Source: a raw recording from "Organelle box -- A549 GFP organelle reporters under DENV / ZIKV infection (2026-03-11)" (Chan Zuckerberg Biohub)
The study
Live A549 human lung adenocarcinoma cells, each well carrying one GFP-tagged organelle marker, are imaged in 3D every 6 h on a spinning-disk confocal in two uninfected wells, one Dengue virus well and one Zika virus well.

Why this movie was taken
It is one of 9 fields of Dengue well C5 with GFP-tagged EDC4, a marker for P-bodies; the collection allows comparison with Zika (D5) and uninfected (A5, B5) fields at the same layout and fixed contrast. It was not chosen for what it shows and may be uneventful. Left: GFP-EDC4, maximum projection, which may not span the whole cell depth; gamma 0.7, and the brightest parts can saturate. Right: label-free phase, one plane, reconstructed from brightfield. 0.353 µm per pixel. Only 4 frames, at 0, 6, 12 and 18 h after the first; filming began a few hours after virus was added, exact delay and dose not given. No channel reports which cells are infected. Cells can move, divide or detach unseen between frames. Bleaching, drift and focus are not corrected. Fields of one well may overlap and are not independent replicates.

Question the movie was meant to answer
Do the distribution and brightness of GFP-EDC4, and the shape and number of cells, change over 18 h in a Dengue-exposed well, and do cells differ from one another?

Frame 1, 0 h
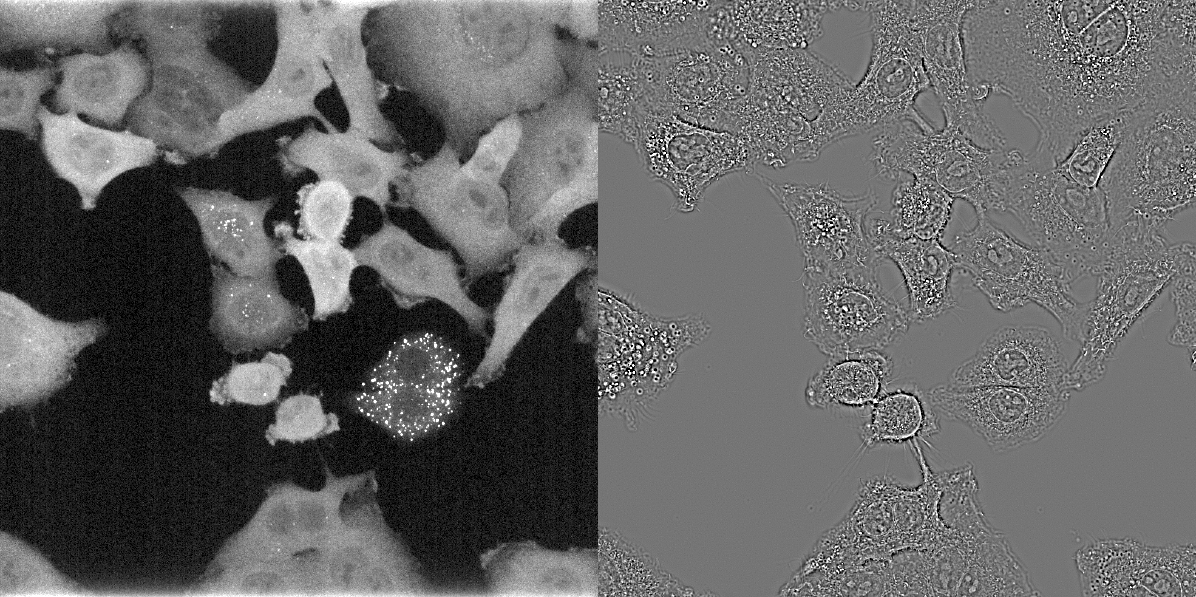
These A549 lung carcinoma cells carry GFP-EDC4, a scaffold that brings the decapping enzyme DCP2 together with its activator DCP1, so that mRNAs lose their cap and XRN1 can degrade them. EDC4 exchanges between a soluble pool and P-bodies, condensates of repressed mRNA and decay factors. Dengue's capped RNA genome replicates in the cytoplasm on ER membranes, and in other work flaviviruses stall XRN1 and reduce P-body number. The movie asks whether EDC4 redistributes, and whether cells survive, over 18 h of exposure.

The cells already differ sharply. Most hold GFP diffusely with few or no resolvable puncta, and the signal extends over their nuclei, so some of it may be nuclear EDC4, cleaved GFP or cytoplasm above and below. Two abutting cells, each with its own nucleus, instead pack EDC4 into scores of bright foci, leaving a dim cytoplasm and darker nuclei; they are probably sisters sharing an expression state. Two neighbours carry intermediate numbers of foci. Without an infection marker, and this early, inherited differences in reporter expression or processing explain this at least as well as virus.

Most cells are spread and attached beside open substrate. A few compact, blebby-edged cells could be recently divided, loosely attached or stressed; their brightness partly reflects thickness.

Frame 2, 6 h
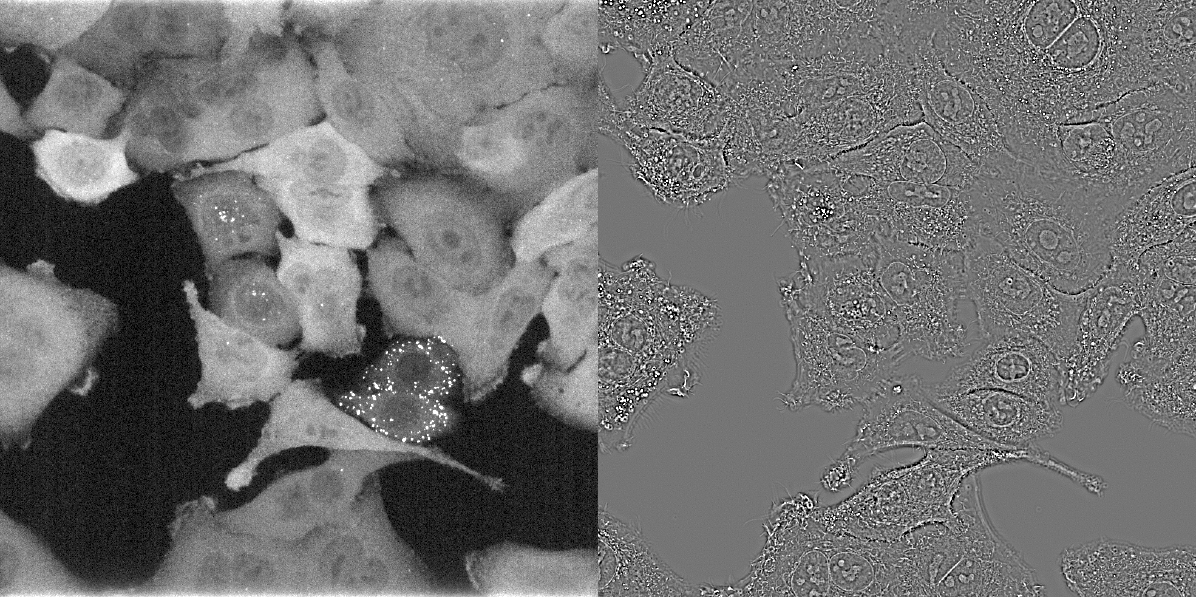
The cells are mainly spreading and tightening contacts, with no sign of widespread death: they now cover about three quarters of the field, up from just over half. The compact, blebby cells have no rounded counterparts now. Flatter, attached cells occupy their neighbourhood, including two with long processes beside the foci-rich pair, so the rounded ones most likely spread out, although six hours is too long to prove identity. That favours recent division or incomplete attachment over terminal stress. Their lower GFP brightness fits thinning and need not mean EDC4 loss. Gaps between the upper cells have narrowed as lamellae meet.

EDC4 partitioning lasts as a cell state but is already easing. The pair still packs EDC4 into about a hundred foci around dark nuclei, down from roughly 130, and the total signal in foci is lower by about a quarter. The upper intermediate cell keeps its foci, the lower has fewer, and the diffuse cells gain few. Individual P-bodies cannot be matched, so they may have dissolved, fused or moved. Persistence over six hours does not show that the state is inherited; in U2OS cells P-body number is not carried from mother to daughters [PMC3534667], though a difference in reporter level could be. A slow or early infection effect remains possible; no general P-body loss is visible.

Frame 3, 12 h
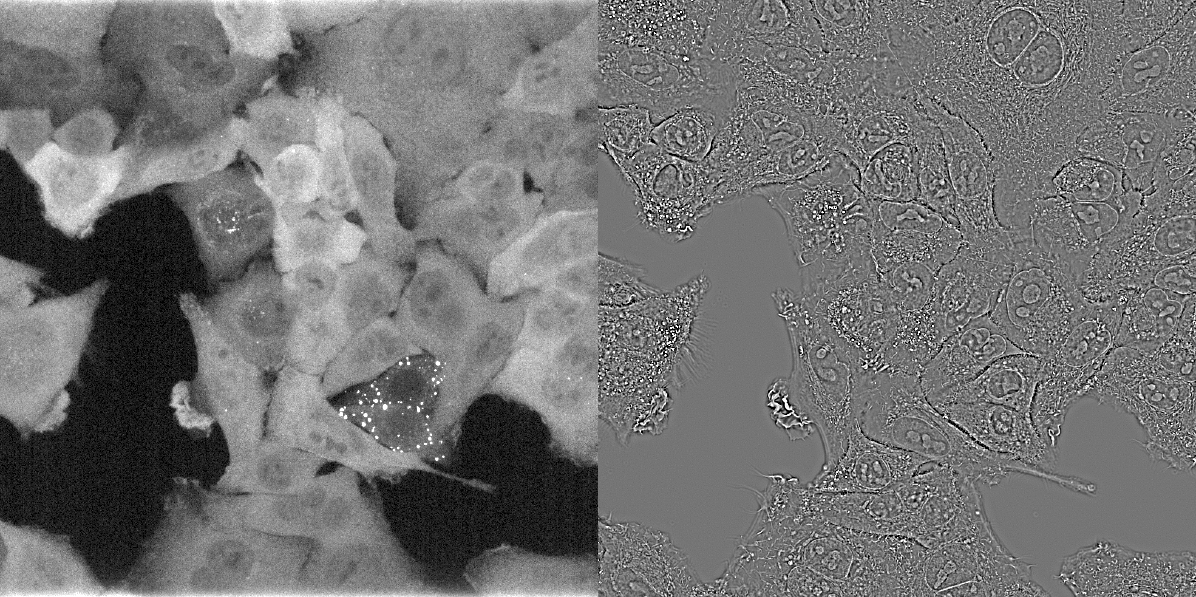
The foci-rich pair is losing EDC4 foci: about 65 remain of roughly 105 six hours earlier, and the signal held in them has fallen by about a third. The small foci thin out most, while the large ones are about as numerous as before and now stand out. Fusion, or growth of large condensates at the expense of small ones, would have kept the total in foci roughly constant, so net dissolution or EDC4 turnover probably contributes. The cytoplasm is still the dimmest nearby, but no darker than before, so some EDC4 may have returned to the soluble pool. Saturation and incomplete depth make the total approximate. Of the two intermediate cells, the upper keeps a tight cluster beside or over its nucleus, among coarse phase-dense granules, while the lower, if it is the same cell, has only faint specks left. So partitioning is less fixed than it looked at 6 h. Virus, cell-cycle stage or crowding could each contribute.

Neighbours have closed the gap around the pair and press it into a wedge. More nuclei crowd the centre, probably through division and migration. A ragged body without a clear nucleus now lies at the sheet's edge, perhaps a dying cell or shed fragment, though uninfected cells also carry ragged, curled edges; the sheet remains largely intact.

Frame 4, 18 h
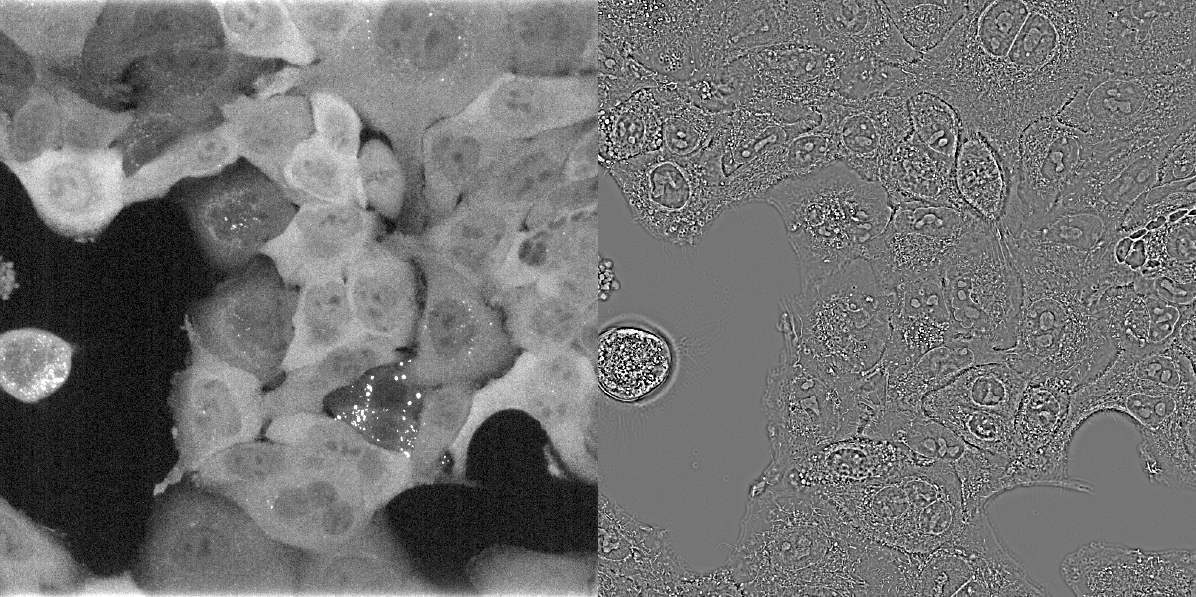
The sheet has lost a spread cell territory across the gap. Bare substrate now surrounds one rounded cell there, its cytoplasm densely granular in phase and packed with EDC4-bright patches beside a darker, nucleus-like area. Faint radial fibres around it suggest that a spread cell retracted in place, though it could have drifted in. Mitosis also rounds cells and leaves such fibres, but I see no chromosome plate, and P-bodies usually dissolve in mitosis [PMC3534667]; rounded mitotic cells in an uninfected well show a plate and smooth EDC4. Stress or early death is therefore likelier, with the bright patches partly due to thickness. A clump of small blebs beside it looks like remains of a dead cell. The ragged body at the sheet's edge is gone.

The foci-rich pair continues to lose foci: roughly 50 remain, mostly along one side, in still-dim cytoplasm, and the pair's visible footprint has shrunk by about a quarter. The survivors are larger on average, mainly because the small ones have gone. A small dark piece with three bright foci lies apart, close to where the pair's lower tip reached at 12 h, perhaps a process cut off by neighbours. The upper intermediate cell keeps its cluster and the lower its specks. Small foci now appear in cells that had almost none at 12 h: the cell above the pair and the large binucleate cell, which also had a few at 0 and 6 h. P-bodies are therefore not generally disappearing and can come back. Infection cannot be assigned to any of these states, and most cells remain attached.

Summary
EDC4 exchanges between a soluble pool and P-bodies, where it scaffolds mRNA decapping. In this Dengue-exposed well, most A549 cells kept it mainly diffuse throughout. At 0 h, one adjoining pair instead held about 130 foci in dim cytoplasm, and two neighbours held intermediate numbers. By 6 h, compact cells had probably spread and the sheet was closing its gaps, covering about three quarters of the field, up from just over half. The pair lost foci at every step, to about 105, 65 and 50, and the signal held in them roughly halved. Small foci went first and large ones did not become more numerous, so net dissolution or EDC4 turnover explains this better than fusion or coarsening alone; saturation and incomplete depth sampling limit the estimate. One intermediate cell kept its cluster while the other's foci faded to specks, and some diffuse cells gained small foci at 18 h. The central sheet crowded with more nuclei, probably through division and migration. Across the gap, spread territory present through 12 h was replaced at 18 h by a rounded, granular cell and nearby blebs, suggesting local injury or death.

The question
Partly. EDC4 distribution differs strongly between cells in every frame, and its clearest change is the pair's steady loss of foci. P-bodies do not disappear generally. Brightness varies between cells and with thickness; the typical level in cells hardly changes, but saturation, bleaching and focus prevent a firm claim about total EDC4. Cells spread by 6 h, more occupy the central sheet by 12 and 18 h, and one rounded cell appears at 18 h, but migration prevents a net count of births and deaths. The movie cannot attribute any change to Dengue: infected cells are unmarked and there are four time points. In four uninfected fields from two wells, bright foci per cell area also fell over the same 18 h as the sheets filled in, so loss of foci does not need virus. None of those fields, nor a second Dengue field, held a cell like the foci-rich pair, which is too rare here to link to infection.

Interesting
1. A large spread cell in the upper sheet contains two tightly apposed nuclei in all four frames. This could be a stable binucleate cell from failed cytokinesis; fusion is possible. Its few EDC4 foci became almost undetectable by 12 h and about ten were present at 18 h, so foci can return in an intact cell. Confidence is moderate; membrane and DNA labels with faster imaging would test it. Such cells may be common without virus.

2. At 18 h, several large, clear, phase-bounded compartments not seen at 12 h line the border of a cell at the right of the sheet, and the largest coincide with a hole in the GFP. This could be swollen endosomes, macropinosomes or ER, fluid trapped between cells, or an engulfed neighbour. Confidence in vacuolation is moderate, in its cause low; dextran, LAMP1 and ER markers with Dengue NS3 staining would separate these.

3. The foci-rich pair has the dimmest cytoplasm among its neighbours, suggesting unusually strong EDC4 partitioning rather than simply high expression, although the share in foci falls with time. It holds tens of foci per cell where 3-9 P-bodies are typical of mammalian cells [PMC3534667], so reporter-driven assemblies are possible. Confidence is moderate for the pattern, low for the mechanism. Endogenous EDC4 and DCP1A staining, FRAP, cycloheximide and NS3 staining would test P-body identity, exchange, mRNA dependence and infection.

